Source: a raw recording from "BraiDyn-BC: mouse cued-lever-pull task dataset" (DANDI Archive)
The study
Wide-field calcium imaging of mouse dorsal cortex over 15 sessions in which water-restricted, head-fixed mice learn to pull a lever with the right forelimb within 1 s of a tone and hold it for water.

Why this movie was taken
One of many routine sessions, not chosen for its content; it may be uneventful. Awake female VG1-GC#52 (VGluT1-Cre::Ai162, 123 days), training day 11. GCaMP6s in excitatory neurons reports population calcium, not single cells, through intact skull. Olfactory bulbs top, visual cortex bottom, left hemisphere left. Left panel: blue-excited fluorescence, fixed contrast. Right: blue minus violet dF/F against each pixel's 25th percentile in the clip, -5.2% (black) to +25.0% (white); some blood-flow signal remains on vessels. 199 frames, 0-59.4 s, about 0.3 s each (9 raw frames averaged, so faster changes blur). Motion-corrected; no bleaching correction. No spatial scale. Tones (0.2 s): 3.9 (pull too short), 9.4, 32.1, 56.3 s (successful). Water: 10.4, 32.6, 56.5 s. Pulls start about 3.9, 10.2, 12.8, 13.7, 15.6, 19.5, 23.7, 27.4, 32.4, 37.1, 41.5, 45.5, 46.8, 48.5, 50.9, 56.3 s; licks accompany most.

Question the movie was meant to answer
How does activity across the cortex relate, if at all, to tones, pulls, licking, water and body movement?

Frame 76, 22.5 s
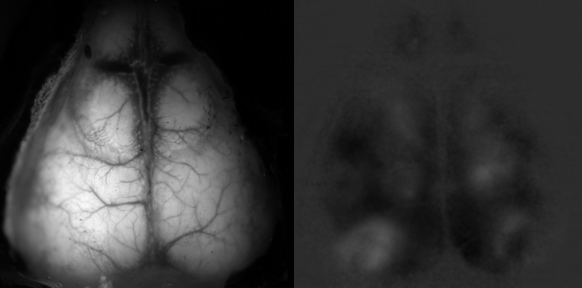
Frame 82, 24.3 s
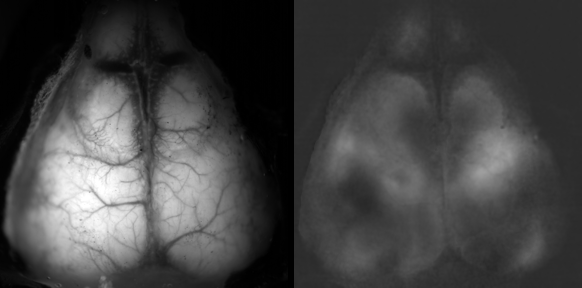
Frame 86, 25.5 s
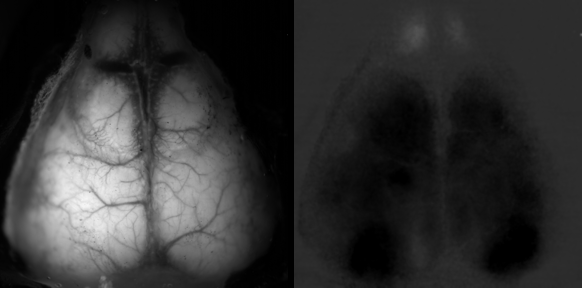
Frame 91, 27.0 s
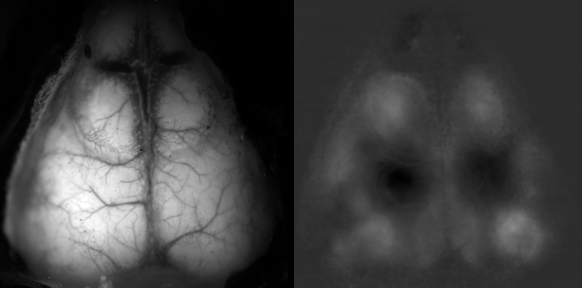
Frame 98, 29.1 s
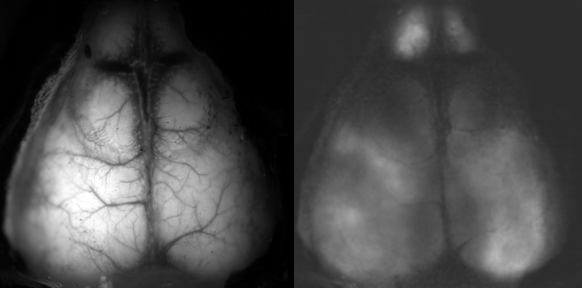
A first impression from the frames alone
The core of the limb/trunk field runs behind its surround, giving a ring on the way up and an island on the way down. Seen: at 20.1 and 24.3 s, soon after pull onset, the left limb/trunk field is a raised ring around a darker centre. At 21.9 and 52.5 s, as the response ends, much the same site stays raised as a round island while lateral cortex around it is below reference. At 7.5, 23.7, 25.5, 27.0 and 50.7 s a compact dip sits at or near this site. The notes treat limb/trunk as one field. Inference: a small sub-area, possibly hindlimb or trunk representation, joins and leaves the movement state later than neighbouring limb and face cortex. This could be a body-part sequence (forelimb and face first, posture or hindlimb later) or a local difference in calcium or blood-flow kinetics. The ring could also be an earlier dip being filled in.

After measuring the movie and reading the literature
Ring in mouse touch map is barely late
A small spot in the limb/trunk part of a mouse's touch map does look like a dark-centred ring after some movements and a bright island after others, but it runs only about a twentieth of a second behind its rim, and how often it counts as ring or island depends on the brightness chosen as zero, so it is poor evidence for a body-part area that joins and leaves late.

What could not be tested comes first: the order of body parts needs raw 30 Hz frames, a touch or atlas map, and hindlimb video. The count that the claim needs came out against it: a ring on the rise and an island on the fall share a pull in 1 of 12 pulls here, 1 of 11 and 0 of 8 in two other sessions of the mouse.

When this mouse pulls the lever, much of its somatosensory cortex brightens. Inside the limb/trunk field a compact spot is darker than its rim by 1-2% around 20 and 24 s, and stands about 5% above outlying cortex at 52.5 s. It also dips before several pulls. It is visible in raw blue, lies between vessels, and is small and reversed in the estimated violet signal, so blood flow is unlikely.

Ring and island are not one event seen twice. The ring compares the spot with its own rim. The island at 21-22 s is the whole field, rim included, left up as lateral cortex falls. Processing matters: each pixel has its own zero, and moving that zero changes the main-movie counts from no rings and 11 islands to 6 rings and 3 islands. The excerpt and the 0.3 s averaging cannot create the dips, but they limit timing, and the display floor hides dip depth.

Timing does not depend on the zero. Core and rim correlate at 0.98, with a lag near 0.05 s. Per pull the corrected signal shows no significant delay; raw blue shows 0.04 s on rise and fall. Delays of 0.05 s and more would have been seen. The lag beats 96-100% of random positions in 5 of 6 movies, three mice of four, so it is real but tiny. It is not special to this site: probable face and posterior-lateral spots lag their surrounds equally, and the core is not late against the face site. It is later than the forelimb site on days 11 and 15, earlier on day 6.

The modest reading is one shared movement signal with varying local amplitude. Within sessions, contrast after onset follows contrast before it (r 0.46, p 0.012), but rings after dips (5 of 9 pulls vs 4 of 22 without) are not significant, and on day 15 contrast follows slope, as a lag predicts. An earlier idea, that the core has specially high gain, failed: random positions have similar gain. Most of the contrast stays unexplained.

Large pre-pull swings of limb cortex are known (PMC9671502). Only the sub-area geometry and the 50 ms are left as new, in one mouse, cause untested.

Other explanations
1) Separate hindlimb/trunk area joining and leaving late (about 0.13). For: lag above 96-100% of random positions in 5 of 6 movies; bilateral in this mouse; in raw blue; day-15 rise and decay p 0.005. Against: a sixth of a frame; the lateral (probable face) spot and posterior-lateral spots lag their surrounds equally, 0.05-0.065 s in the main movie; core not late against the face site (0.00 and 0.01 s, blue), contrary to 'face first'. Partly for: later than the forelimb site in day 11 (0.08 s rise, p 0.02; blue 0.04 s, p 0.23) and day 15 (blue 0.06 s, p 0.02), but earlier in day 6.
2) Slower calcium kinetics where amplitude is larger, as the source of the lag (about 0.3). For: lag rises with gain across positions in 4 of 6 movies (rho 0.24-0.49). Against: reversed in one (-0.22) and absent in one.
3) Zero setting: per-pixel percentile (about 0.5 as a large part of the ring/island sign). For: a check. Against: the compact dips are large and visible before pulls whatever the zero.
4) Blood flow or vessel (0.05): opposite in violet, between vessels.
5) The 21-22 s island made by lateral cortex falling below reference around the whole field: seen.

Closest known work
Nearest, opened in passages: PMC9671502, mice pulling a lever by choice; limb somatosensory cortex has the strongest slow pre-pull oscillations and most information on upcoming pulls. Same: large limb-cortex swings before pulls. Differs: atlas-area averages, no core/rim geometry. Left as new: only the sub-area dip/ring geometry and a lag of about 0.05 s. 
PMC12307678 (opened in passages): same dataset; area-level decay differences, no sub-area structure. PMC5883328 (opened in passages): voltage imaging, locomotion hyperpolarises somatosensory areas; related state modulation, other signal and behaviour. PMC10097678 (opened in passages): forelimb proprioceptive map; no hindlimb sequence. PMC7142160 (search abstract only): activation sequences in association cortex.

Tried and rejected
Not possible here: raw 30 Hz latencies, touch or atlas mapping, body-part video. Rejected: vessel/violet origin. Lag alone: lowers residual SD only from 1.13 to 1.04. Gain alone: gives no rise/fall asymmetry. High gain as special to the core: not distinct from random positions (sites in a check had been picked for high contrast, which favours gain above 1). Dip-then-ring as a count: not significant. Core as specially movement-linked: load correlates as well with the rim (0.83) as the core (0.81) in the main movie, and contrast follows load in 4 of 6 movies. Searches found no report of the ring.

